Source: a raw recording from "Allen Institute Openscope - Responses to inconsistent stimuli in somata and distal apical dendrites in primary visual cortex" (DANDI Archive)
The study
Head-fixed mice on a running disc were habituated over days to visual sequences with consistent features, then shown occasional inconsistent events during two-photon imaging of primary visual cortex. Each mouse was imaged in one plane: cell bodies or distal apical dendrites of layer 2/3 or layer 5 pyramidal neurons. The study asks how these compartments respond to pattern-violating stimuli and whether this changes with experience.

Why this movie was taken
It is one excerpt of many, not chosen for what it shows, and may be uneventful. It is from session 1 of 3 deposited for an awake male mouse, 82 days old (Rbp4-Cre_KL100;Camk2a-tTA;Ai93). The single grey panel shows GCaMP6f fluorescence (brighter when calcium rises with activity) in one plane 375 µm deep, at layer 5 cell bodies. Squares flow leftward (temporal to nasal) at 50 degrees/s throughout; from 15.3 to 19.3 s, 25% of them reverse. Recorded running speed is 0 cm/s throughout; pupil diameter (2 s means) is 0.25 to 0.34 mm. The clip runs 0 to 47.58 s in 160 frames, about 0.3 s each. Pixels are 0.781 µm. Nine raw frames are averaged per frame, so faster changes are blurred. The authors motion-corrected the stack; it is lightly smoothed, with fixed contrast, and may be rotated or mirrored.

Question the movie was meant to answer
Does fluorescence of layer 5 cells change over time, and is any change related to the inconsistent flow?

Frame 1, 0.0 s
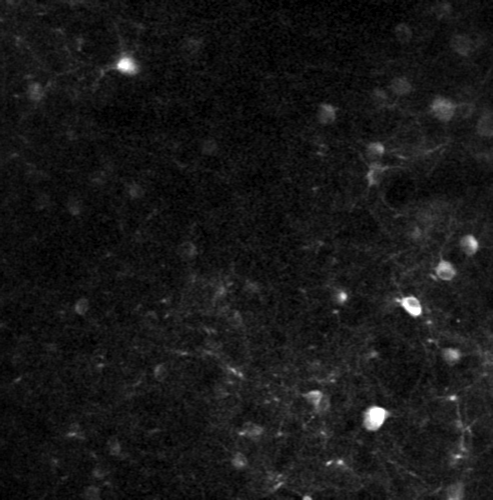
These are layer 5 pyramidal neurons of mouse primary visual cortex, the main output cells to targets such as the superior colliculus, thalamus and striatum. Their basal dendrites and somata receive mostly local and feedforward visual drive, while their apical tufts near the surface collect much of the feedback from higher areas. When a cell spikes, voltage-gated channels admit calcium, GCaMP6f binds it and brightens, and the signal decays over some hundreds of milliseconds, so bursts will show better here than single spikes. The experiment asks whether these somata, driven by steady leftward flow, change their firing when a quarter of the squares reverse at 15.3 s, as a prediction-error account might expect.

At the start the mouse is stationary and the flow is consistent, and the population looks sparse: a handful of somata are bright, many more are barely above the neuropil. Two neighbouring cells show a cytoplasmic ring around a dimmer nucleus, as expected of an indicator largely excluded from nuclei, and some extend short dendrites. The brightest soma looks filled, perhaps from high calcium, heavy expression or nuclear indicator. One frame cannot separate these; only changes over time will reveal activity. The dark round gap among upper cells is probably a blood vessel.

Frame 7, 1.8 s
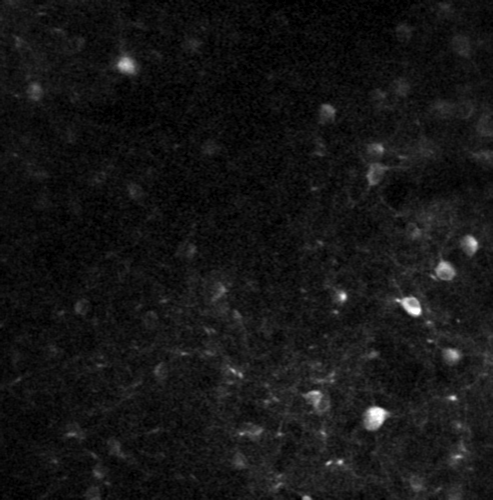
Individual layer 5 cells are firing briefly and at different times while the flow is still consistent and the mouse still. The clearest is a triangular soma beside the large, filled lower-right cell: it brightens between 0.3 and 0.6 s together with its proximal dendrites, peaks near 0.9 s, then is back near its starting level by 1.5 s. That fast rise and slower decay fit a short spike burst, probably with action potentials back-propagating into the dendrites, although averaging hides which compartment led. A curved process at the right edge flashes at 0.6 s, and another cell near the lower edge lights up with a long process around 1.2 s and has lost about half of that rise by 1.8 s.

Other cells are coming down from activity that began before the clip: a soma high in the group above the vessel fades nearly to background, the filled upper-left soma dims and loses sight of its dendrites, and the large lower-right soma declines too. The ring-shaped cells below the vessel change little, so their brightness may reflect resting calcium or expression, or sustained firing. This asynchronous activity is the baseline against which any response to the reversal must be judged.

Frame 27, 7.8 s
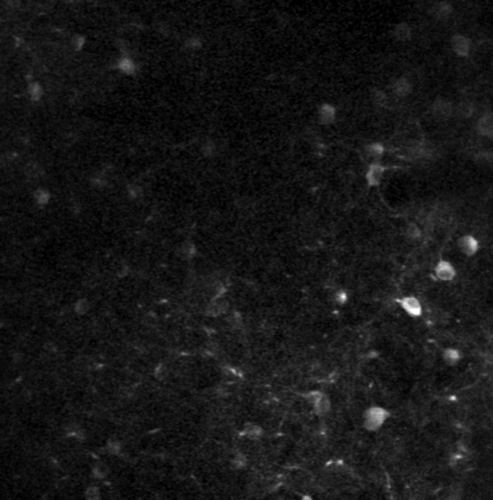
Layer 5 cells keep firing independently under consistent flow, and some show repeat activity. The triangular soma sinks to a lower level by 3.9 s, so its earlier apparent return to baseline was incomplete or interrupted by more spikes. It then flares at 6.9 s with its proximal dendrites and is mostly dim again by 7.8 s, as expected of another brief burst. Its rounder neighbour shows no comparable flare, so shared visual drive is not enough to make adjacent cells fire together.

At 5.7 s the curved process at the right edge that flashed at 0.6 s lights up again along with a bright spot at its end, then fades. It probably belongs to a neuron whose soma lies outside this plane. Two weakly labelled cells on the far left are brighter at 7.8 s.

The filled upper-left soma and the large lower-right soma both decline smoothly, with time constants near 3 s, too slowly for GCaMP6f decay after one burst. Their firing may be tapering, or calcium or the indicator may be slow to clear in these two cells. The brightest ring-shaped cell stays nearly constant apart from a small, one-frame rise at 5.7 s, and its ring-shaped neighbour hardly changes.

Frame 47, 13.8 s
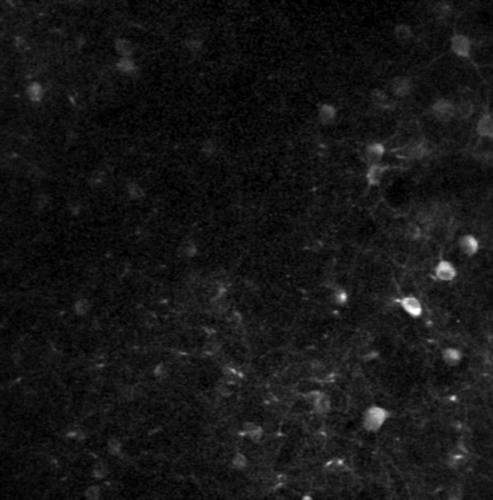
Layer 5 cells keep firing in brief, mostly staggered bursts under the unchanged flow. The triangular cell flares at 8.1 to 8.4 s, its strongest event so far, and again at 10.5 s. At 8.7 s a soma near the lower left lights up strongly and is faint again by 9.9 s. At 10.8 to 11.1 s the ring-shaped cell nearer the vessel brightens together with several dendrites, then falls most of the way back by 11.4 s and rises a little again at 12.0 s. Spikes probably back-propagated into its arbor, and its persistently bright soma clearly still has room to report a burst. The brighter ring-shaped cell beside it stays level, so being next to a bursting neuron does not recruit it.

A compact point among the lower cells flashes at 9.3 and 11.1 s, probably a crossing trunk. Above the vessel, one soma peaks at 9.6 s and a cell at the tissue edge at 10.8 s. By 13.8 s the edge cell is bright again and another soma nearby has brightened along with thin dendrites. This partial co-activity, perhaps from shared input or chance overlap, precedes the reversal by 1.5 s, so similar small clusters afterward would not by themselves show a response to it.

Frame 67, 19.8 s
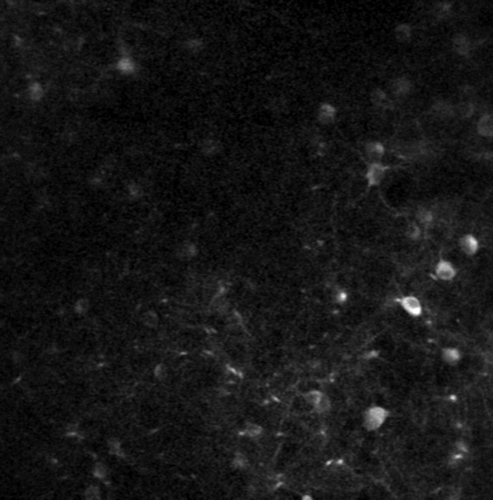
Two sites above the vessel fire together 0.9 s before the reversal, and layer 5 activity then stays sparse and staggered through it (15.3 to 19.3 s). At 14.4 s an isolated soma there brightens sharply within one frame with a dendrite, while a compact point at the edge of a nearby round soma flares with radiating branches. The point is probably the apical trunk of a deeper neuron, and both sites have lost most of the rise by 15.0 s. The reversal cannot have caused this event, and the somata that were active at 13.8 s were already fading.

During the reversal there is no population-wide rise. At 16.8 s a soma that had been nearly invisible lights up in the lower centre and is mostly dim again by 18.0 s, a likely short burst from a cell with low resting calcium. The triangular soma beside its rounder, dim neighbour brightens by 16.8 s, peaks near 17.7 s and has faded by 18.9 s. Also at 17.7 s a branching dendrite in mid-field and a long process beside the brightest ring-shaped cell appear briefly, probably belonging to neurons centred outside this plane. A point near the lower-right edge brightens at 15.3 s and again at 18.6 s, but it had flashed at 5.1 s too. The lower upper-left soma rises from 18.0 s and its partner at 18.6 s; only the lower one remains clearly bright at 19.8 s.

Somata start events at about the same rate as before, roughly 2.5 per second among 31 followed, so these scattered onsets resemble baseline and one trial cannot show that the reversal caused them.

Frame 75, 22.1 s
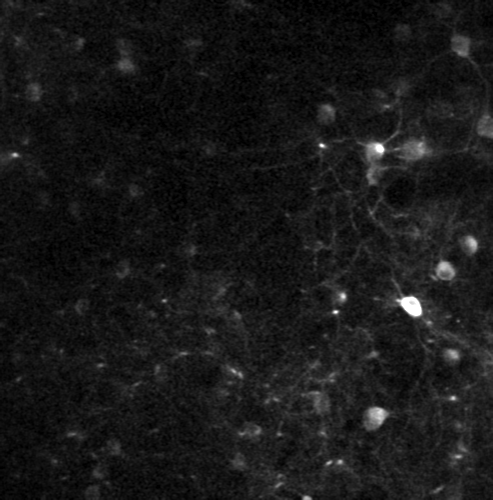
Consistent flow has returned, and layer 5 cells fire in quick succession, each lighting its own arbor, more densely than during the reversal. The large soma near the lower right brightens at 20.9 to 21.2 s with thin dendrites, then falls most of the way back by 21.8 s. The brightest ring-shaped cell follows at 21.8 s, with processes above and below it, and is still high at 22.1 s.

At 22.1 s the compact point at the edge of the round soma above the vessel flares again, now with a blurred soma on one side and a second bright point on the other. The isolated soma that fired with it at 14.4 s stays dim, so the two are separate cells and their link is not obligatory. The edge cell and the soma farther up, which rose together at 13.8 s, also brighten together again. A wide dendritic web appears with them, probably from several neurons whose spikes invaded their dendrites. Bright points with radiating branches, as in the lower centre at 20.6 s, are probably apical trunks of deeper cells crossing the plane and giving off oblique dendrites.

This local co-activity comes 2.8 s after the reversal ended and resembles the pre-reversal clusters. Shared input is plausible; a delayed response to the flow change is not established.

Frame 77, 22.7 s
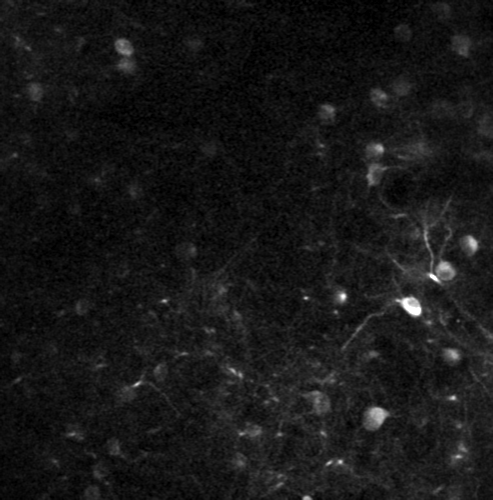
Activity passes from the group above the vessel to other layer 5 neurons within about 0.6 s, another staggered sequence under consistent flow. The dendritic web is almost gone by 22.4 s, while the compact point and the nearby somata dim more gradually. Thin dendrites usually clear calcium faster than somata because of their high surface-to-volume ratio.

Beside the round, ring-shaped soma below the vessel, a bright spot and its branches rise at 22.4 s and strengthen by 22.7 s while that soma stays steady. They probably belong to a different neuron, perhaps a deeper cell's apical trunk with oblique dendrites. A process reaching away from the brightest soma also strengthens as that soma declines slightly, so its owner is uncertain.

The upper cell of the upper-left pair brightens by 22.4 s without a matching rise in its partner, again showing independent firing.

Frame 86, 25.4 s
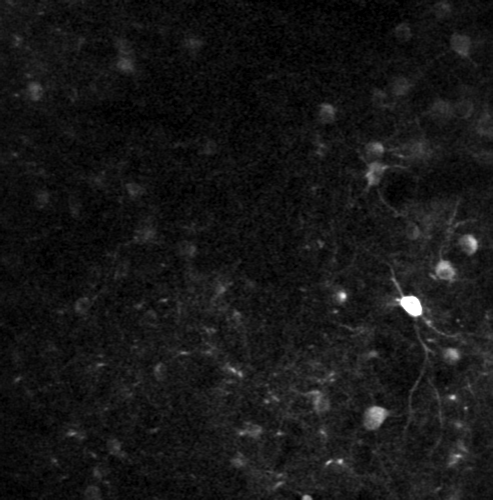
The brightest layer 5 cell, below the vessel, fires a strong burst at 25.4 s after a quiet stretch under consistent flow, its second in under 4 s. From 23.3 to 25.1 s its soma stays a steady ring, then within one frame it brightens until the ring is lost, probably because display saturation and out-of-focus light hide the nucleus. Dendrites light with it on both sides, including two long descending branches that also lit at 21.8 s, consistent with back-propagating spikes repeatedly invading the same arbor. The oblique process that lit at 22.7 s stays dark during this burst, so it more likely belongs to another neuron.

Before this, the thin branches of 22.7 s have vanished by 23.3 s. A branching point in the lower left extends its visible process at 23.3 s, a second one nearby flashes with branches at 23.6 s, and both have faded by 23.9 s. The triangular cell flares at 23.0 s and again at 24.5 s, each time fading within about 0.6 s and without its rounder neighbour. The upper-left soma also fades.

This burst, 6.1 s after the reversal ended, resembles the spontaneous or flow-driven bursts seen before it.

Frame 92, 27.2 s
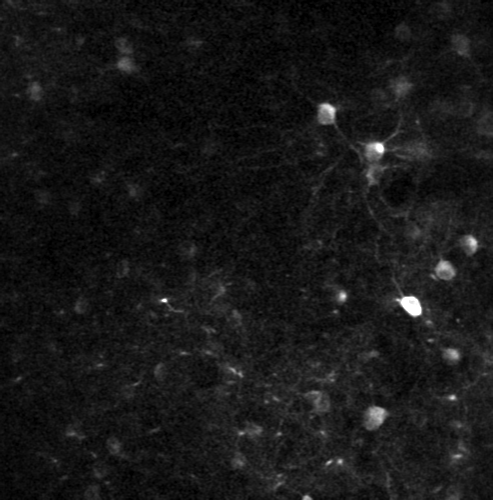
Two layer 5 sites above the vessel become active together at 27.2 s, within one frame of about 0.3 s, after staying dim through 26.9 s. The isolated soma brightens with its dendrites. At the edge of the neighbouring round soma, the compact point flares with radiating branches, while the irregular cell touching it does not brighten. This is the pairing seen at 14.4 s, before the reversal, with much the same branches. At 22.1 s the point fired while this soma stayed dim, so they are separate neurons that share some input or activity rather than one cell. The returning point and branches strengthen the idea that a deeper neuron's apical trunk passes there. Two joint events could still coincide by chance, and because the first came before the flow changed, this one, 7.9 s after it ended, needs no reversal to explain it.

Before this, the brightest cell's long descending dendrites fade by 26.0 s while its soma stays high, as expected if thin branches clear calcium faster, and the soma rises slightly again at 26.9 s. The lower upper-left soma flares with radiating dendrites at 26.3 s and has lost most of them by 26.9 s. A point with a short branch then lights among the left-hand cells at 26.9 s and strengthens by 27.2 s, probably another crossing trunk.

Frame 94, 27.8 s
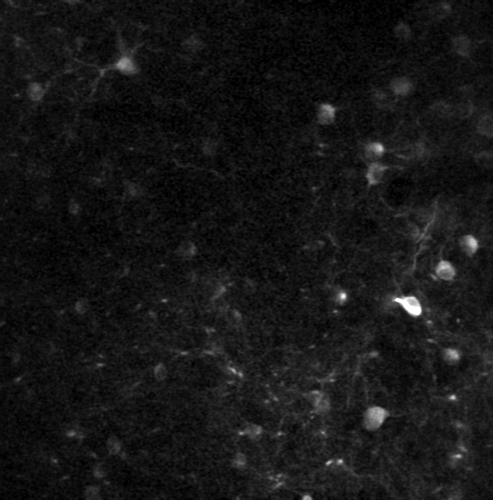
Activity moves away from the pair above the vessel to other layer 5 neurons, with no population-wide response 8.5 s after the reversal ended. The compact point at the round soma's edge and the surrounding dendritic web fade sharply by 27.5 s, while the neighbouring soma dims more gradually through 27.8 s. The point among the left-hand cells also nearly vanishes by 27.5 s, so its event was brief.

The lower upper-left soma then fires again, brightening at 27.8 s with a branched arbor that was dark one frame earlier. This second flare within about 1.5 s suggests repeated bursts, with spikes probably invading the dendrites each time.

The brightest soma keeps declining and its dimmer nucleus reappears, yet a short process touching it brightens at 27.8 s, as thin branches light between it and the vessel. That mismatch favours another neuron's process beside the soma, perhaps a deeper cell's trunk, although a local dendritic calcium rise remains possible.

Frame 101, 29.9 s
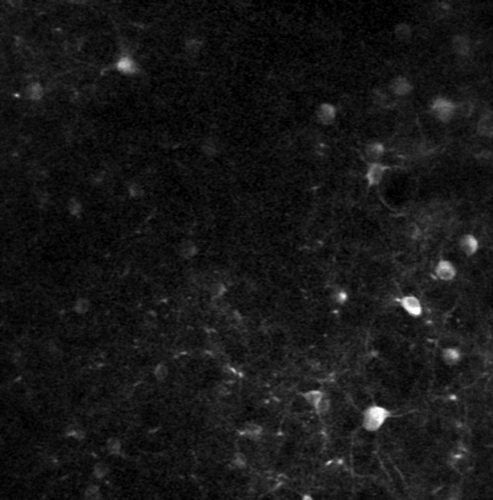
After a lull from 28.4 to 29.3 s, several separate layer 5 neurons fire almost together under consistent flow. A cell high above the vessel, nearly invisible before, brightens by 29.6 s and further by 29.9 s. Within that last step, the large lower-right soma flares along with dendrites on several sides, probably carrying back-propagating spikes. The triangular cell also rises with its descending process, and its rounder neighbour again does not follow. A shared input or chance overlap could align these cells, but 10.6 s after the reversal ended nothing ties them to it.

Earlier, the lower upper-left cell's arbor stays lit through 28.1 s and disappears by 28.4 s while its soma remains visible, again showing faster dendritic decay. The process touching the brightest soma weakens by 28.1 s, just as the branches toward the vessel vanish. That shared timing modestly supports a separate neuron owning both, while the soma declines slowly.

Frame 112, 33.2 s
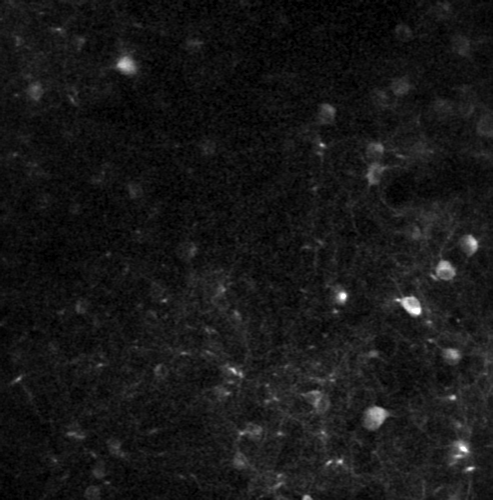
The near-synchronous burst of 29.9 s breaks up, and layer 5 activity returns to separate, staggered events under consistent flow. The large lower-right soma loses nearly all its visible dendrites by 30.5 s but stays moderately bright, again fitting faster calcium clearance in thin branches. The triangular cell falls over the same step, and the cell high above the vessel sinks almost to background by 33.2 s.

The lower upper-left cell flashes its arbor at 30.2 s, then lights a wider, branched one from 31.1 s, probably as spikes invade its basal and oblique dendrites each time. Its soma steps up with each flash to a peak near 31.4 s, so successive bursts add up before earlier signal has cleared. Most of the arbor is gone by 31.7 s, while the soma fades more slowly.

A compact point beside the brightest soma strengthens by 32.6 s. By 33.2 s, points near the lower-right edge, one left of the vessel and a far-left process have also brightened. Several are probably trunks or dendrites of out-of-plane neurons. Their loose coincidence, 13.9 s after the reversal ended, gives no evidence of a response to it.

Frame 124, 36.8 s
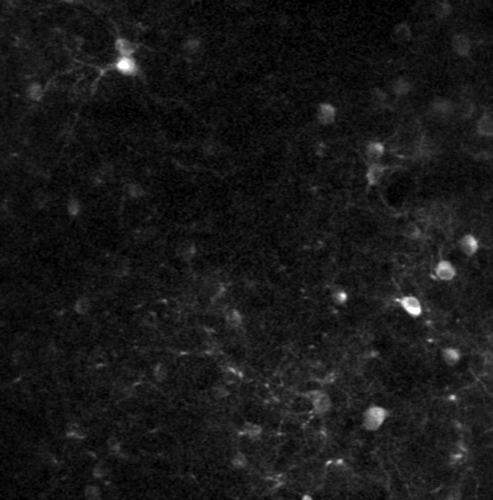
Two layer 5 cells fire the clearest events here. The brightest soma below the vessel bursts at 34.7 s: its ring fills in and its upper dendrite and descending branches light, the same arbor as in its earlier bursts, and the branches are dark again by 35.0 s. About 17 s after the reversal ended, the lower cell of the upper-left pair fires again. Its soma declines through 35.6 s. By 36.2 s a branched arbor has lit up, reaching several tens of micrometres, probably through back-propagating spikes. At 36.8 s the soma and proximal branches are brighter still while the farthest branches look fainter, so firing probably continued as thin distal dendrites cleared calcium. Its upper partner begins to brighten at 36.5 s, later than the first cell, so the two are only loosely coupled.

Two weakly labelled cells farther down the left side brighten together at 34.4 s. One has faded by 35.0 s; the other dims by 35.6 s, then rises again by 36.2 s, so a brief shared onset did not keep them aligned. The point near the lower-right edge fades by 33.8 s and flashes again at 35.0 s, a repeat event in probably the same out-of-plane neuron.

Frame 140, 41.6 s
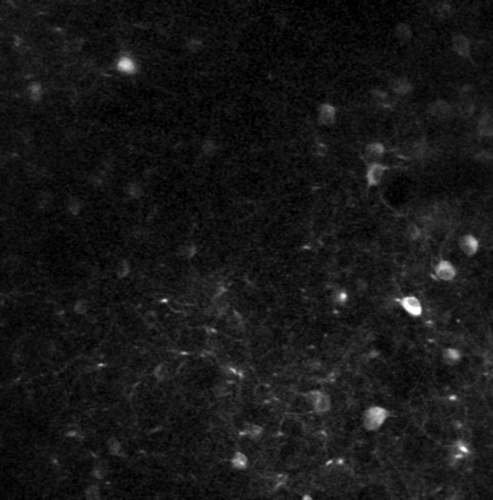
The lower cell of the upper-left pair keeps firing in repeated bursts, and by 37.7 s its arbor is brighter and wider than at 36.8 s. The fainter far branches I noted then were therefore a pause or partial invasion before renewed spiking. Distant thin segments toward the lower right light and fade with the arbor, so they are probably its distal basal or oblique dendrites, although the links are not continuous in this plane. Nearly all branches are dark by 38.3 s and the soma declines, then at 39.5 s soma and arbor brighten together again, another burst. The branches soon darken while the soma falls with a time constant near 3 s. Renewed firing therefore explains part of its long brightness, and slow somatic decay the rest. Its upper partner has mostly faded by 37.7 s.

Other neurons fire separately. The brightest soma flares at 38.0 s and more strongly at 41.3 s, when its descending dendrites light. A small lower-centre soma flares at 38.3, 39.5 and 41.6 s, a soma above the vessel peaks at 39.5 s, and the large lower-right soma brightens with descending dendrites at 40.1 s. At 22.3 s after the reversal ended, this supports ongoing staggered activity rather than a reversal response.

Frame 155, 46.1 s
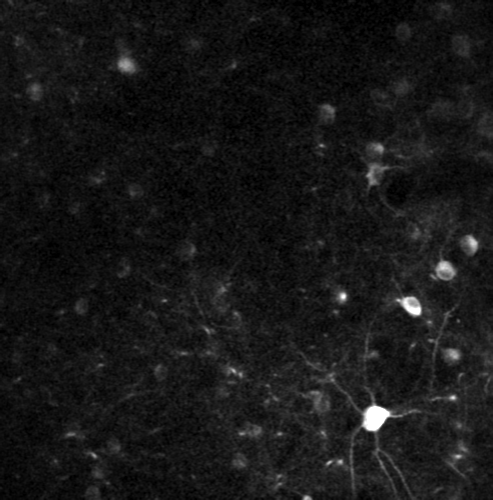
The large lower-right layer 5 neuron fires its strongest visible event so far, after several seconds with only a small rise at 42.2 s. At 45.8 s its soma is already brightening and thin descending dendrites appear. By 46.1 s the soma saturates the display and dendrites have lit on nearly all sides, including a descending branch that forks. This fits a high-frequency burst, with back-propagating spikes opening calcium channels throughout its basal and oblique arbor. Detached segments farther to the right light at the same time and may be its dendrites re-entering the plane, though the gaps leave their ownership uncertain.

One neighbour does join at the start: the ring-shaped cell nearer the vessel bursts at 45.8 s and has nearly recovered by 46.1 s, just as the large cell peaks. The brightest ring-shaped soma and the round cell beyond stay steady, so this is a partial coincidence and not a local wave. The brightest soma had its own burst at 43.4 s, with descending dendrites lit, while a far-left process flashed; the lower upper-left soma rises at 43.1 s and a weak cell near the top edge at 44.0 s. The small lower-centre soma and the point near the lower-right edge have faded by 42.5 s.

Coming about 26.8 s after the reversal ended, even the largest event needs no inconsistent flow to explain it.

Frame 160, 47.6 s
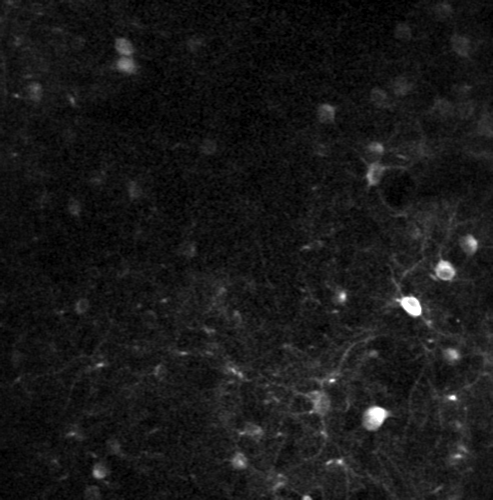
The large lower-right layer 5 neuron has ended its burst, and activity passes to other cells. By 46.4 s its arbor is nearly dark while the soma stays bright and fades slowly, again fitting faster calcium clearance in thin dendrites. The detached segments fade with the arbor, modestly supporting that they belong to this cell.

At 46.7 s the irregular cell beside the vessel flares with dendrites, one curving around the vessel, and is mostly down by 47.0 s; its round neighbour does not follow. A small lower-left soma then flashes at 47.0 s, and the upper cell of the upper-left pair brightens at 47.3 s without its partner. At 47.6 s the brightest ring-shaped soma rises, its ring-shaped neighbour rises less, and the branches between them could belong to either. A compact point and curved processes light near a dim lower-centre soma, perhaps a crossing trunk.

Across the clip, layer 5 fluorescence clearly changes, but bursts before, during and 28 s after the reversal look alike. Somata begin events at about 2.5 per second before and during it and about 3 per second after, so this single trial shows no response attributable to it.

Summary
Layer 5 pyramidal neurons integrate mostly local and feedforward drive on their basal dendrites and feedback on their apical tufts, then send spikes to other cortical and subcortical targets. GCaMP6f reports the calcium that enters when they fire. Here the mouse was still, and activity was sparse and staggered throughout: most cells brightened for about a second or less, often with their dendrites, while most neighbours stayed dim. The triangular soma flared repeatedly, most strongly at 8.4 s, and the brightest ring-shaped cell burst at 21.8, 25.4, 34.7, 41.3 and 43.4 s, each time lighting much the same arbor. Small clusters formed at 13.8 to 14.4, 22.1, 27.2 and 29.9 s. The lower upper-left soma lit a wide arbor at 31.1, 37.7 and 39.5 s, and the large lower-right soma fired its strongest visible event at 46.1 s. Arbor-wide signals probably reflect back-propagating spikes. Dendrites usually darkened before their somata, as reported for layer 5 cells in awake visual cortex [PMC6974354].

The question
Fluorescence of layer 5 cells clearly changes over time: compare 19.8, 27.2 and 46.1 s, where different somata and dendrites are lit. No change can be tied to the inconsistent flow, so the movie answers the question partly. Somata began events at about 2.5 per second both before and during the reversal and about 3 per second after it. Cells that brightened within it (16.8 to 18.9 s) behaved as others did before (8.4, 10.8, 14.4 s) and long after. Onsets were densest in the four seconds or so after consistent flow returned (16 soma onsets, against a median of 11 for equal windows). A delayed effect is possible, but the pupil was also narrowing then, from 0.34 to 0.25 mm by 24 to 26 s, and one trial cannot separate flow, arousal and chance. The same kind of count rose about fivefold in another mouse's clip around the start of running, so a broad change of that size would have been seen here; small or cell-specific responses would not. Traces averaged over many reversals are needed.

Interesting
1. Two filled-looking somata, the lower upper-left and large lower-right cells, decay with time constants of roughly 2 to 3 s, against about 0.2 to 1 s in other cells. Renewed bursts, as at 39.5 s, prolong the upper-left cell's brightness, but the decay after that burst is slow too. Nuclear indicator is a candidate, since nucleus-filled neurons expressing another GCaMP variant, GCaMP6m, had slower transients [PMC9699699]; strong calcium buffering or continued weak firing are others. The slow decay is clear, its cause is not. Cell-attached recording during imaging, plus a nuclear marker, would separate these.

2. Above the vessel, an isolated soma and a compact point on its neighbour's edge lit together at 14.4 s, before the reversal, and at 27.2 s, yet at 22.1 s the point fired with other cells and this soma stayed dim. The point is probably a deeper neuron's apical trunk. Their traces match better than at any time shift within the clip, which suggests shared input, but it rests on two joint events. A z-stack would trace the trunk, and whole-session traces would test the coupling.

3. Adjacent cells often fired apart: the triangular cell flared at 23.0, 24.5 and 29.9 s without its round neighbour. The Rbp4-Cre line labels both intratelencephalic and pyramidal-tract neurons [PMC11469677], so they may belong to different projection types, or simply receive different inputs. Independence is moderately certain, the reason speculative. Retrograde labelling and direction-tuning measurements could test it.

